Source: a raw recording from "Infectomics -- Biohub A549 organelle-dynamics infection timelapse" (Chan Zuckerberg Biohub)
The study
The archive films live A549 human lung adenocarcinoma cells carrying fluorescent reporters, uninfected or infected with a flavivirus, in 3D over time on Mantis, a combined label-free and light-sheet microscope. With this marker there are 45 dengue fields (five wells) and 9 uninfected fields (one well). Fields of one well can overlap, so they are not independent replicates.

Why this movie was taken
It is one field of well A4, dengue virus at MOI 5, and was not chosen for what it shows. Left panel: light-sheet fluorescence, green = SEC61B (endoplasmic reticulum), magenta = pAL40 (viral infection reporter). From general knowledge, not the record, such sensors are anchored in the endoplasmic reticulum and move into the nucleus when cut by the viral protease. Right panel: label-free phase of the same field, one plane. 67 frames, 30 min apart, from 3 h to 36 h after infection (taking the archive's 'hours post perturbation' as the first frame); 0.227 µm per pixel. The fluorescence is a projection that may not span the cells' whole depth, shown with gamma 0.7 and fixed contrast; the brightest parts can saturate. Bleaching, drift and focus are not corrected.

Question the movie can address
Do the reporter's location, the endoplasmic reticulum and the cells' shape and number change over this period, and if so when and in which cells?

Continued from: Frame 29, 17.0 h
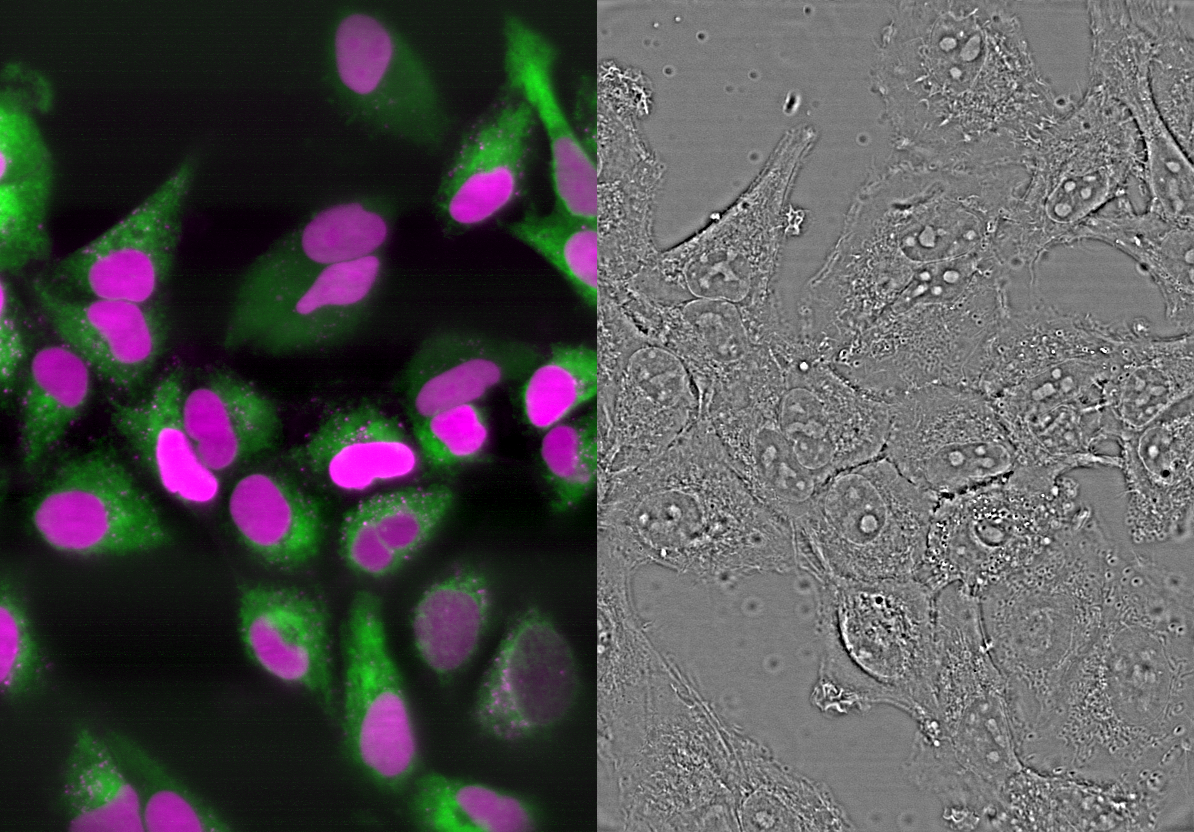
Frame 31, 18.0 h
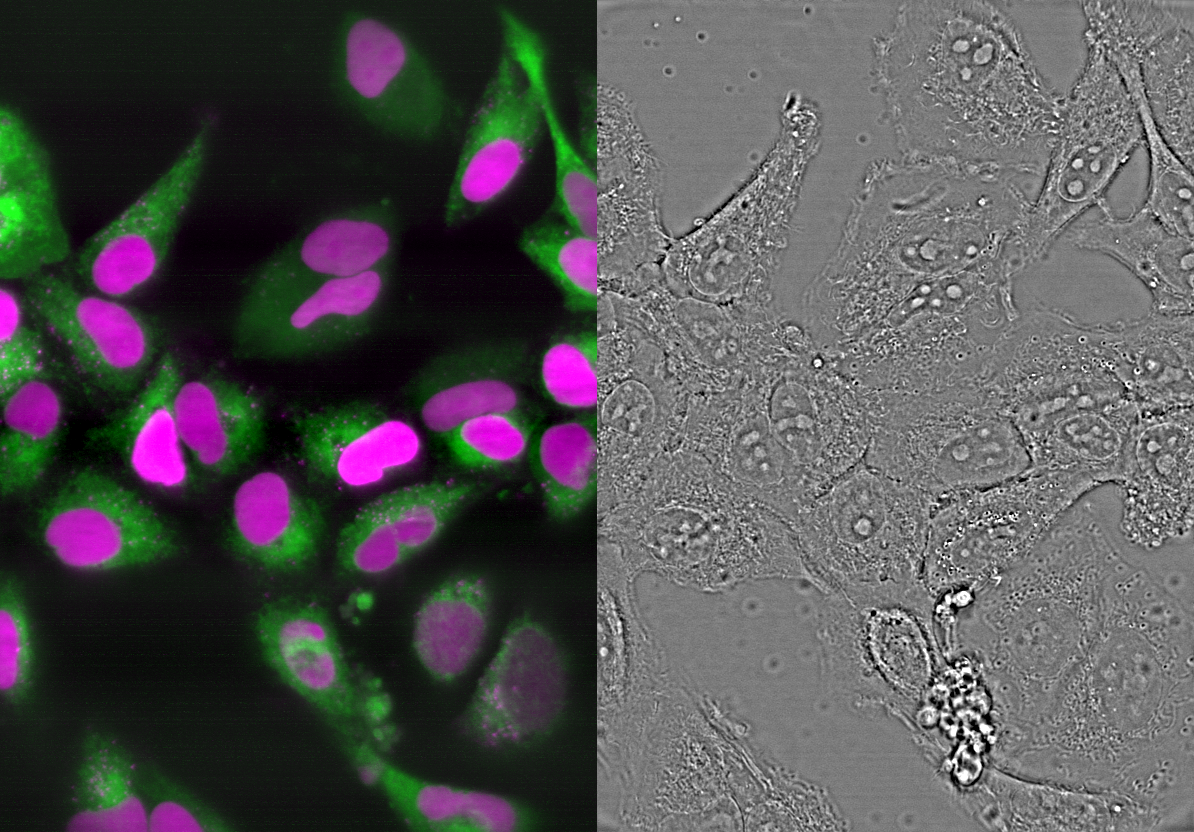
The first clear death in this field happens within an hour, and it looks apoptotic. The elongated, SEC61B-rich cell beside the square lower cell is still spread at 17 h with a filled nucleus. By 17.5 h it has shrunk into a blebbing body around a narrowed nucleus that still holds pAL40, and by 18 h it is a cluster of refractile fragments. These carry SEC61B but little pAL40, probably because membrane-bound protein stays in the pieces while soluble reporter leaks out or is degraded, though raised fragments may lie partly outside the projection. Infection may have contributed, but neighbours with stronger nuclear pAL40 remain spread, so reporter level alone does not predict death.

The square cell's nuclear indentation persists and deepens: a SEC61B-rich zone now separates two pAL40-filled poles, and its nuclear signal weakens. That favours lasting perinuclear ER rearrangement, without proving it viral. The recovered blebbed cell elongates with both nuclear profiles filled, while the 4.5 h daughters remain unequal.

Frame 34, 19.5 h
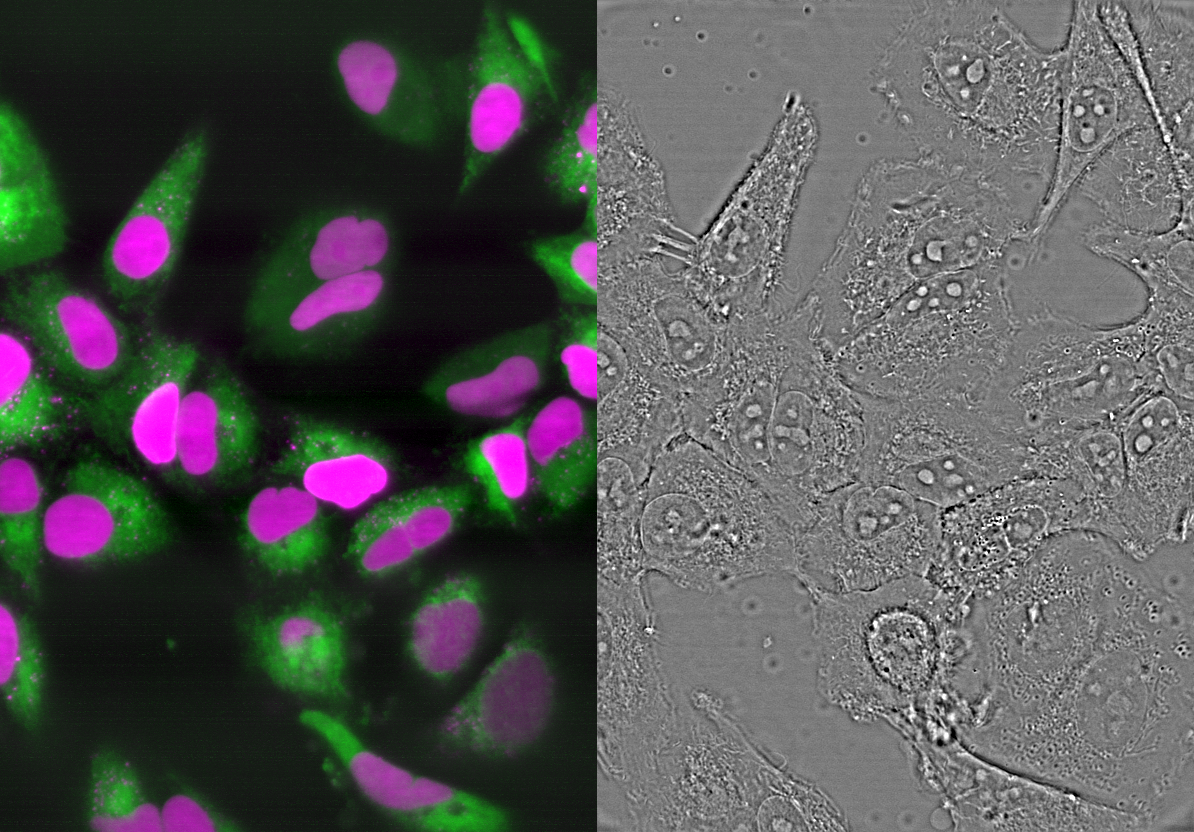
The square lower cell is losing its visible nuclear pAL40 pool while staying alive. By 19 h reporter forms a cap at one pole of the nucleus, and by 19.5 h only a small patch remains beside a rounded SEC61B-rich mass. Phase shows a granular ring there, but the cell has respread a broad lamella, which argues against imminent collapse. ER or a viral membrane compartment may be displacing the nucleus, but ER lying over it, reporter leakage or nuclear damage could also explain the change.

The dead cell's remains stretch and disperse, and few refractile or SEC61B-positive pieces are left by 19.5 h. They probably detached or degraded; engulfment by neighbours is possible but not shown.

Several filled nuclei in the centre notch or change outline between frames without losing pAL40, consistent with pushing by neighbours and the cytoskeleton on intact envelopes. The 4.5 h daughters stay the dimmest. Elsewhere the ER remains intact, and I see no new mitosis or death.

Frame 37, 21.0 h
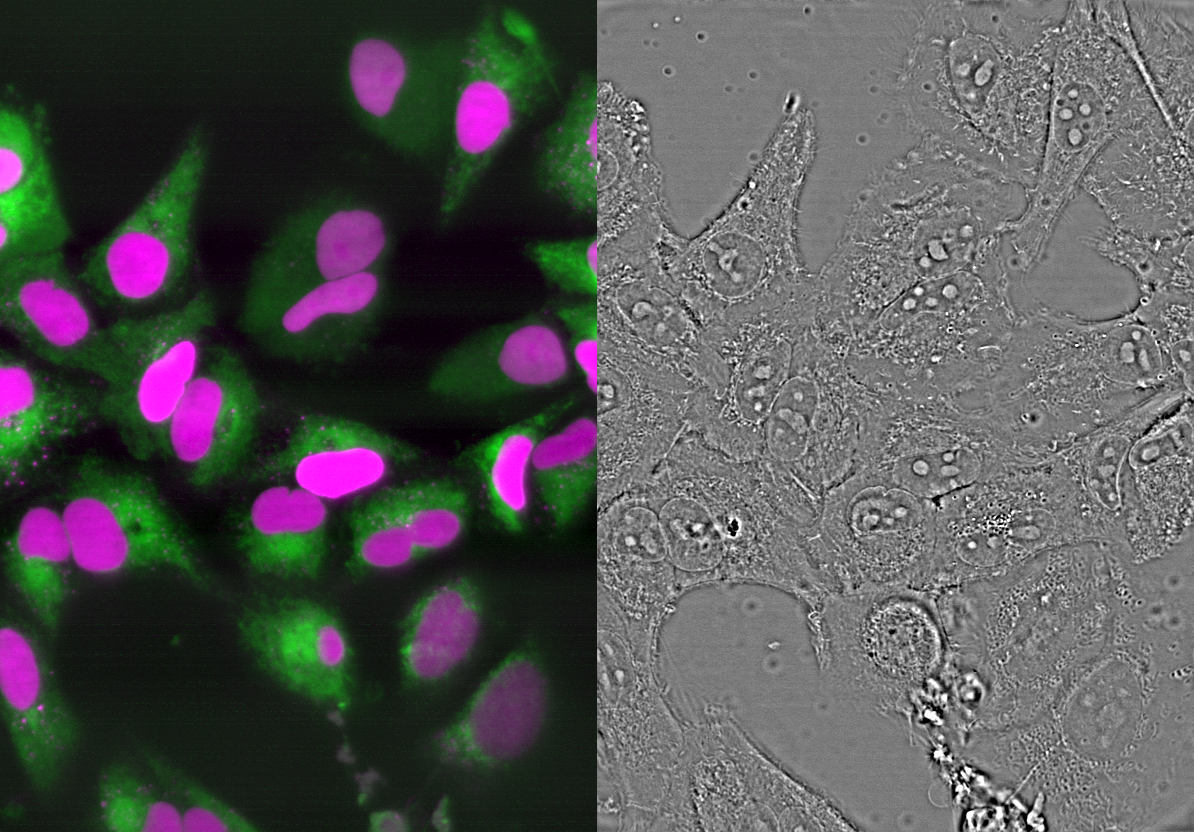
A second apoptotic-looking death now occurs, again in a SEC61B-rich spindle cell near the square one. It is spread at 19.5 h with a filled nucleus; by 20 h it is a cluster of rounded bodies, some holding pAL40 and others mainly SEC61B, as expected if nucleus and ER are packaged separately. By 20.5 to 21 h only refractile debris with faint signal remains. Followed back along the bottom edge, this cell came from the division of the large bottom cell at about 12 h, as did the first cell to die. The two deaths, 2.5 h apart, were therefore probably in sisters that inherited a shared vulnerability, such as a similar viral load. Neighbours with brighter nuclear reporter survive.

The square cell partly corrects my last reading. Its pAL40 patch almost vanishes by 20.5 h, then a compact oval appears at 21 h beside the SEC61B-rich mass and granular ring. That favours a nucleus displaced or hidden by this compartment over permanent reporter loss, although a nuclear fragment or engulfed debris could look similar.

A bright right-hand nucleus becomes crescent-shaped beside dense SEC61B, worth following as a possible second case. Elsewhere nuclei stay filled; the 4.5 h daughters remain dimmest.

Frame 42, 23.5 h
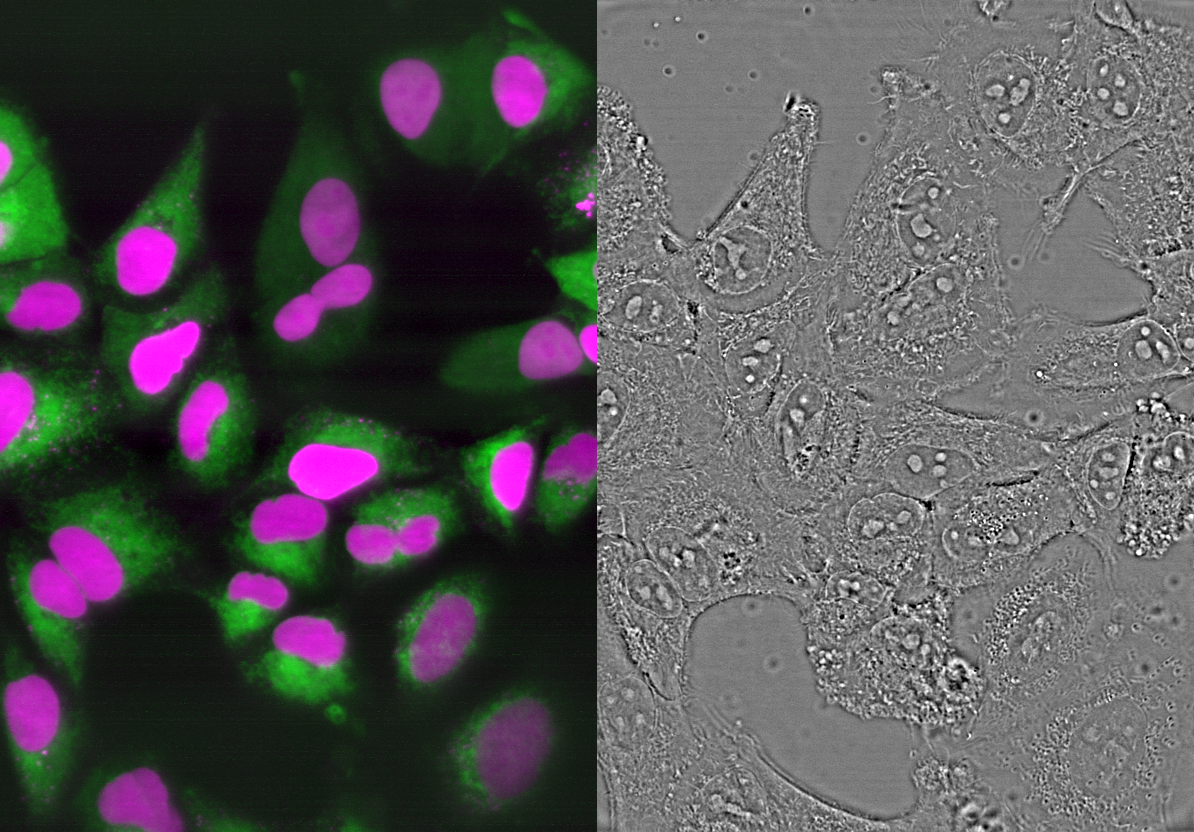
The square lower cell was entering mitosis, so my earlier suggestion of nuclear loss or damage was wrong. By 21.5 h it rounds, pAL40 spreads through the cytoplasm, and SEC61B membranes encircle a zone that probably holds the chromosomes. Two daughters are visible at 22 h. The lower one refills its nucleus by 22.5 h and the upper by 23 h, as both respread. The small pAL40 patch seen before division could hardly have supplied that much reporter. Most of the nucleus, probably the granular ring in phase, therefore likely sat above the projected depth, with ER beneath it. A strongly indented nucleus and dense ER did not stop this cell from dividing.

The right-hand crescent nucleus rounds out, arguing against a fixed viral compartment there. Its edge neighbour now keeps pAL40 in a cap beside SEC61B, with a beaded margin; a raised nucleus could explain this too. The central nuclei indent further without losing reporter, the 4.5 h daughters stay dimmest, and I see no new death.

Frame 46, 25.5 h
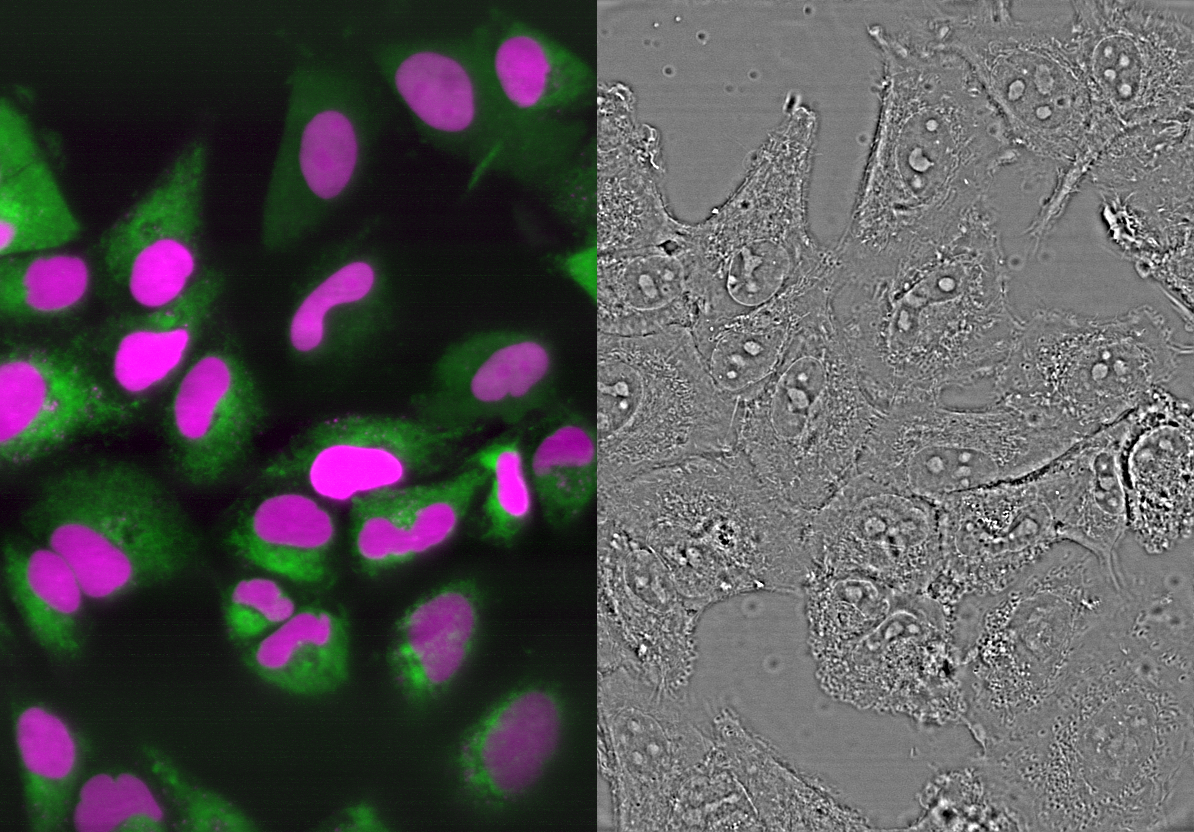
Protease release looks largely settled by now, while nuclear shape keeps changing, which suggests that cytoskeletal and ER forces are remodelling nuclei whose envelopes still hold reporter. The dim upper-central cell shows this best: its single elongated nucleus is pinched into two pAL40-filled lobes at 23.5 h and by 24 h is one smooth, bent shape again, so it relaxed or turned in view. In the recovered blebbed cell above the dim 4.5 h daughters, the two nuclear profiles are joined by a visible bridge of pAL40, so it most likely holds one lobed nucleus rather than two.

In the square cell's lower daughter, the nucleus re-forms as an oval after mitosis but bends around a SEC61B-rich zone by 25.5 h, echoing its mother. Dense perinuclear ER has therefore returned within hours; virus-induced membranes or an ordinary centrosomal region could explain it.

At the right edge, the capped cell contracts and rounds in phase while its cap persists. Its SEC61B-rich neighbour's nucleus narrows, perhaps under pressure. Rounding could precede mitosis or death. I see no completed division or new death.

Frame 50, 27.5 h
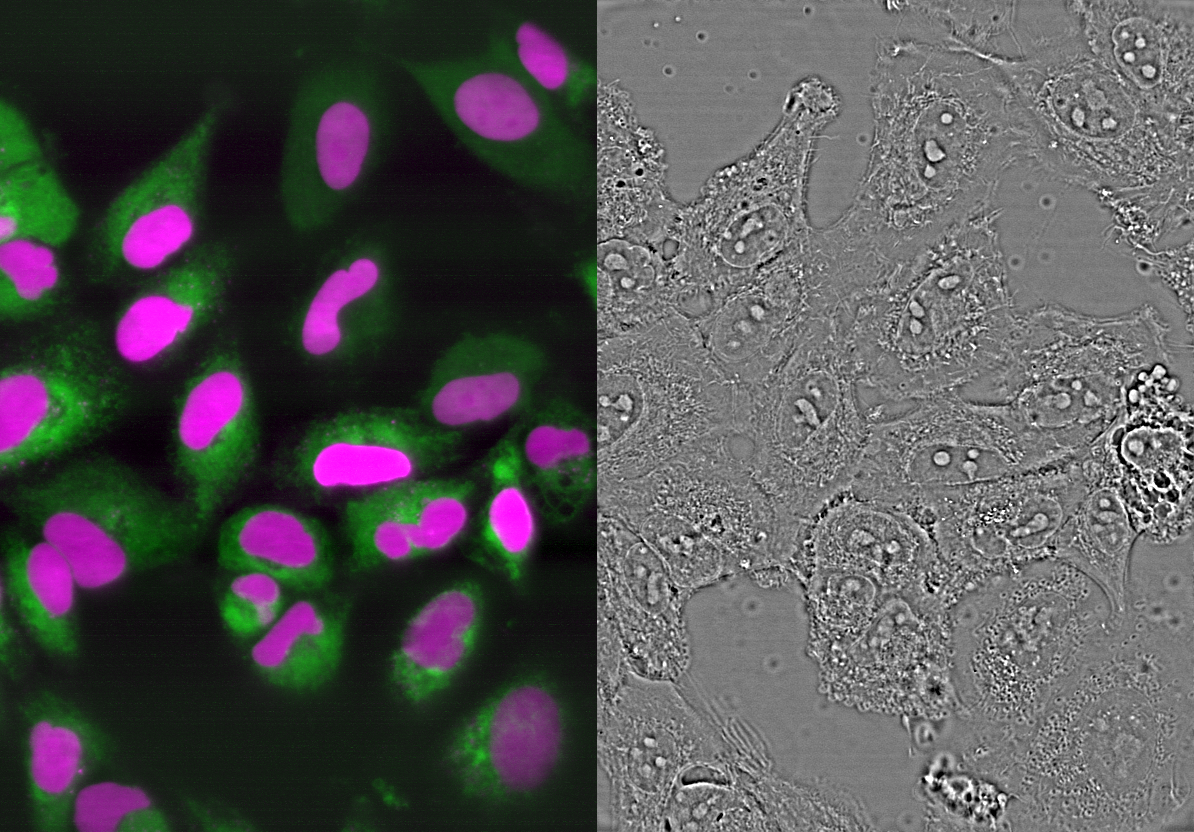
The cell at the right edge with the pAL40 cap is under stress rather than entering mitosis. It blebs by 26 h, and by 27 h phase shows a rounded body packed with vacuoles. At 27.5 h SEC61B surrounds dark, round spaces, while the nucleus is still distinct and holds pAL40, so its envelope has not dispersed. Swollen ER would look like this, but so would large endosomes or macropinosomes pressed between ER sheets. It may be dying, though it has not fragmented, and a viral cause is unproven.

Its SEC61B-rich neighbour stays alive, extends an ER-filled process, and its narrowed nucleus broadens again, so that compression was reversible. The joined upper-central nucleus develops a constriction by 27.5 h without losing reporter, and the lobed central nucleus pinches further; nuclear shape is therefore still changing in both directions.

At the bottom edge, refractile material carries faint SEC61B without visible pAL40, possibly cell remains. Elsewhere reporter stays nuclear, and I see no new division.

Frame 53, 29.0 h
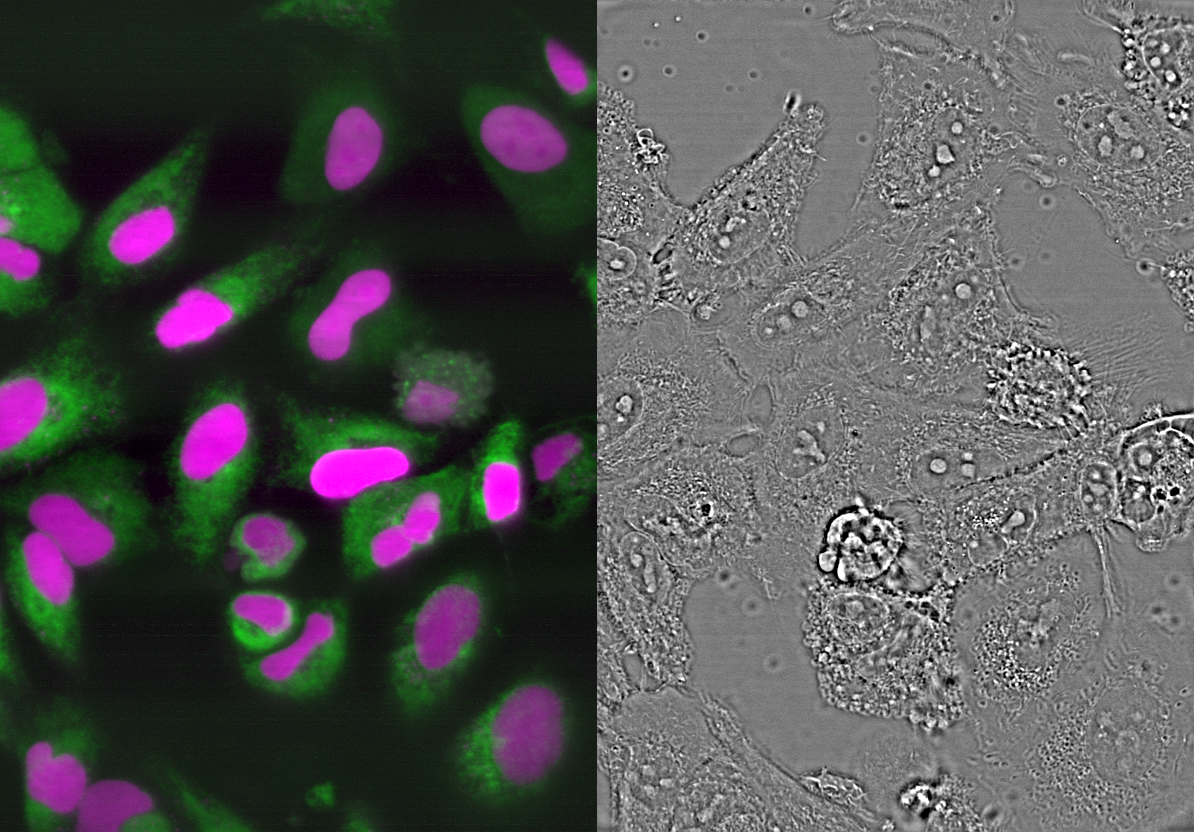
Cell death is now spreading beyond the two SEC61B-rich sisters, so neither their lineage nor high SEC61B is needed for it. Two more cells collapse almost together. The SEC61B-dim cell below the bent upper-central nucleus is still spread at 28.5 h, though already granular in phase. By 29 h it has shrunk away from its retraction fibres, its SEC61B is broken into puncta, and pAL40 has partly spread out of a smaller, blurred nucleus, as a failing nuclear envelope would allow.

The top cell of the cluster beside the square cell's daughters changes within the same half hour into a compact, refractile, blebbing body. Its shrunken nucleus still holds pAL40, which with the coarse blebs favours apoptosis over mitosis. Infection is a plausible cause, since I found no such collapse in the uninfected fields sampled up to this age, but brighter reporter cells survive here.

The vacuolated edge cell develops a smooth, ballooned outline, suggesting swelling rather than recovery, and the top-right cell has begun to bleb. The 4.5 h daughters stay spread.

